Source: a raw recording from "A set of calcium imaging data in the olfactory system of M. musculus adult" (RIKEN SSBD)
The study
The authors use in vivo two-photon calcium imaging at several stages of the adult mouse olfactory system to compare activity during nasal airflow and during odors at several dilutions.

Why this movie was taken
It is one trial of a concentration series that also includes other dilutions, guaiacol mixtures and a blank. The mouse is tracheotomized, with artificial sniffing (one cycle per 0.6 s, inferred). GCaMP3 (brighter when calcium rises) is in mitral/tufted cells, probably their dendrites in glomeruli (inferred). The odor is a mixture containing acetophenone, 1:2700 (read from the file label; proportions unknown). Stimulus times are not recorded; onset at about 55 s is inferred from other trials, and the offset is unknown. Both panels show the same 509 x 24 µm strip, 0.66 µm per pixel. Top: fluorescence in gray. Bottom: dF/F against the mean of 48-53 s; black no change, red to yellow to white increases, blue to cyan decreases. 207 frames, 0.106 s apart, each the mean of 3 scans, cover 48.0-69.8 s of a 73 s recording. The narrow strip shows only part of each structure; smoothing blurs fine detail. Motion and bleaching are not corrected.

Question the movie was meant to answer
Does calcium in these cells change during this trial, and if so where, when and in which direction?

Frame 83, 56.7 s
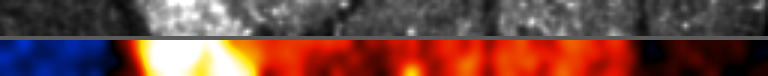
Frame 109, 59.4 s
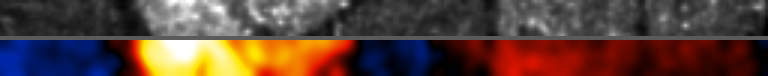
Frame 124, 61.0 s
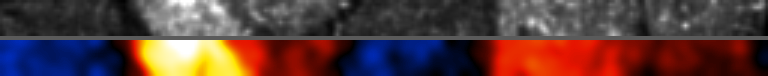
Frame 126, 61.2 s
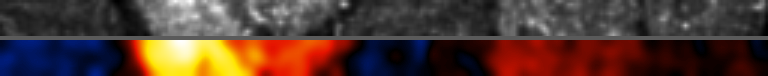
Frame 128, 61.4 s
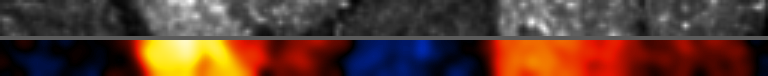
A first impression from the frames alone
A glomerulus with no excitatory phase is held flat, without sniff rhythm, for the whole odor period. Seen: calcium sinks to about -11% by 55.8 s and stays there with almost no rhythm until about 61.1 s, while neighbours pulse. It then rises past baseline by 62.0 s and the rhythm returns. Unlike the third domain, it has no preceding burst and follows odor presence closely. Inference: the two suppressions probably have different mechanisms. This one could be lateral inhibition from the strongly active first domain, or direct odor inhibition of its sensory neurons. It lifts while the first domain is still at about 80-96%, so inhibition simply proportional to first-domain activity does not explain the release.

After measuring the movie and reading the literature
Odor silences one glomerulus and its sniff rhythm
In one mouse, a spot in the brain's smell centre that normally flickers with every sniff dimmed and lost most or all of its flicker for about six seconds in four of four odor trials, but not in the single no-odor trial, and afterwards flickered more strongly than before.

What was not tested comes first. Where the inhibition acts is unknown: there is no terminal imaging, no silencing of a neighbour, no stimulus record and only one mouse.

The domain left of the first dark gap is a mitral/tufted glomerulus, or part of one, that in clean air flickers at 1.67 Hz with artificial sniffing. In the main trial it sinks with no preceding rise to about -25% on the linearized gray panel (about -11% in the colour panel), below its lowest baseline trough of -11%. It stays there until 61.2 s and crosses baseline at 61.8 s. Sniff amplitude falls from 7.6 to 1.3%, while C and E pulse two to three times more strongly, so airflow continued.

This happens in 4 of 4 odor trials (-23 to -25%) and 0 of 1 blank. The rhythm falls to noise in 2 of 4 and leaves a residue in 2 of 4. Recovered rhythm is larger than baseline in 4 of 4, but the blank also rises late by 9%, so only part of the overshoot is due to odor.

Could processing have made it? Each frame averages three scans (0.106 s), too short to hide a 0.6 s cycle, and smoothing over 4 um cannot darken a domain 60 um wide. The percentage depends on the unsubtracted offset. The strip cuts the domain, and an excitatory part outside it would be missed. Clipping, duplication and lateral shift were not found; a small change in fine structure in odor (0.94-0.95 against 0.98-0.99) leaves slight defocus possible.

Is bright neighbour B in control? Not in strict proportion: mean B of +276 and +40% give the same depth, and at matched B domain A is low during odor and high after. But within the plateau A anticorrelates with B in 4 of 4 trials, over only 4-7 points. B may contribute; saturation and slow indicator decay also weaken the test. A leaves its plateau 0.2-0.4 s before C falls in 4 of 4. That both mark odor offset is inferred.

Domain D bursts to +234 to +316% and is flat and low at 62-65 s while A is pulsing again, in 4 of 4. Different time courses are seen. Different mechanisms are not shown.

Nearest paper opened is PMC11908152: 14% of categorized mitral/tufted glomeruli are purely suppressed. PMC6597857 describes suppression of ongoing activity under artificial inhalation, and PMC7335155 inhibited sensory neurons. The probable source paper could not be read. I score this a real, repeatable response in one domain, and a new case of a known kind; what is left is the rhythm loss below the airflow troughs and the two time courses.

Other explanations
1. Direct odor inhibition of A's sensory neurons (about 40%). For: loss of airflow drive, odor-locking, no onset excitation. Against: must occur for both mixtures, which may share components; weak A-B anticorrelation. Untested.
2. Lateral inhibition from other glomeruli, visible or off-strip, pre- or postsynaptic, possibly saturated (about 55%). For: A-B correlation negative in 4 of 4 plateaus; time of C's offset. Against: A is flat while C pulses; A-C correlation is inconsistent (-0.64, -0.24, +0.89, +0.73), and A leaves its plateau before C falls in 4 of 4.
3. Inhibition strictly proportional to B calcium (under 5%). Against: matched-B values and equal depth.
4. Movement or focus (about 3%). Fine structure in A correlates 0.94-0.95 between baseline and odor, against 0.98-0.99 within baseline, in 4 of 4, so a small change exists; it is 0.96-0.98 after odor. Lateral shift is 0 px near the gap. A 1 px best match over the wider strip in the 2 acetophenone trials has low correlation (0.58-0.59), as bright B reshapes the image. Focus was not measured directly.
5. Clipping, undershoot, bleaching, absent airflow: not supported.
6. Hemodynamic absorption (under 5%): not tested; sharp border and lost rhythm argue against.
7. Valve or flow effect: the blank has one brief dip to -17% near 55.8 s and about ten low frames at 61.1-62.0 s (-3 to -8%). This could be flow or trace odor (D rises to +77% in the blank). It may contribute at onset and offset, but not for six seconds.

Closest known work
Nearest paper opened: PMC11908152, two-photon mitral/tufted glomeruli in awake mice; 14% of categorized glomeruli are purely suppressed (type D), with single-trial time courses; acetophenone was one odor. Same: suppressed glomeruli beside excited ones. It also summarizes Economo et al. 2016: excitation predicts the proportion of suppressed glomeruli but poorly the amount of suppression. Left as new, within the passages I read: the quantified loss of a sniff rhythm below its troughs, release timing, and two suppression time courses in one strip.
PMC6597857 (opened): odor suppression of ongoing activity in mitral and tufted cells under slow artificial inhalation; commoner at 2 Hz (citing Economo). Differs: cells, slow sniffing.
PMC7335155 (opened): inhibitory responses and antagonism in sensory neurons and terminals; supports rival 1. It cites Inagaki et al. 2020, not read.
PMC13116878 (opened): airflow-driven basal glomerular activity; background.
PMC6367436 (opened; abstract only returned): strong lateral inhibition scarce, from about 5% of surrounding glomeruli.
PMC6474342 (Economo et al. 2016; tried, a check, not open): probably the closest precedent, judged from citing papers.

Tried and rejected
Measurements against my reading:
- A anticorrelates with B within the plateau in 4 of 4 trials, so 'independent of B' was withdrawn.
- Residual sniff rhythm above noise in 2 of 4 trials, so 'abolished' was narrowed.
- A leaves its plateau 0.2-0.4 s before C falls in 4 of 4. The earlier 'within 0.2 s' used a six-frame average, which cannot resolve that.
- D was not silent during odor in Acp2700 (amplitude 7.1% at 57.5-61 s); its silence there begins near odor offset. In the other 3 it is flat at 57.5-61 s.
- The blank also shows a short dip to -17%, a low stretch at 61.1-62.0 s and a late rise (+9% at 63-69.8 s, +13% after 66 s), so part of the post-odor overshoot is not odor-specific. In both guaiacol trials the overshoot is slow (+4 and +9% at 62-65 s).
- The blank's display brightness is about twice that of the odor trials, so percentages there are not strictly comparable.
- Matched-B bins are small (Gua300 n=2 after odor; Acp900 190-240% n=1, where A was still -9%).

Rejected: strict inverse relation to B; equal rhythm loss in the blank; summed visible neighbours as driver (means +73, +64, +23, +22% at 60.5 s with similar A).
Errors: a check sniff frequency for the main movie (1.325 Hz) was wrong, replaced; the a check D half-release in Acp2700 is spurious; a check was a wrong id; checks not open; a check no match.

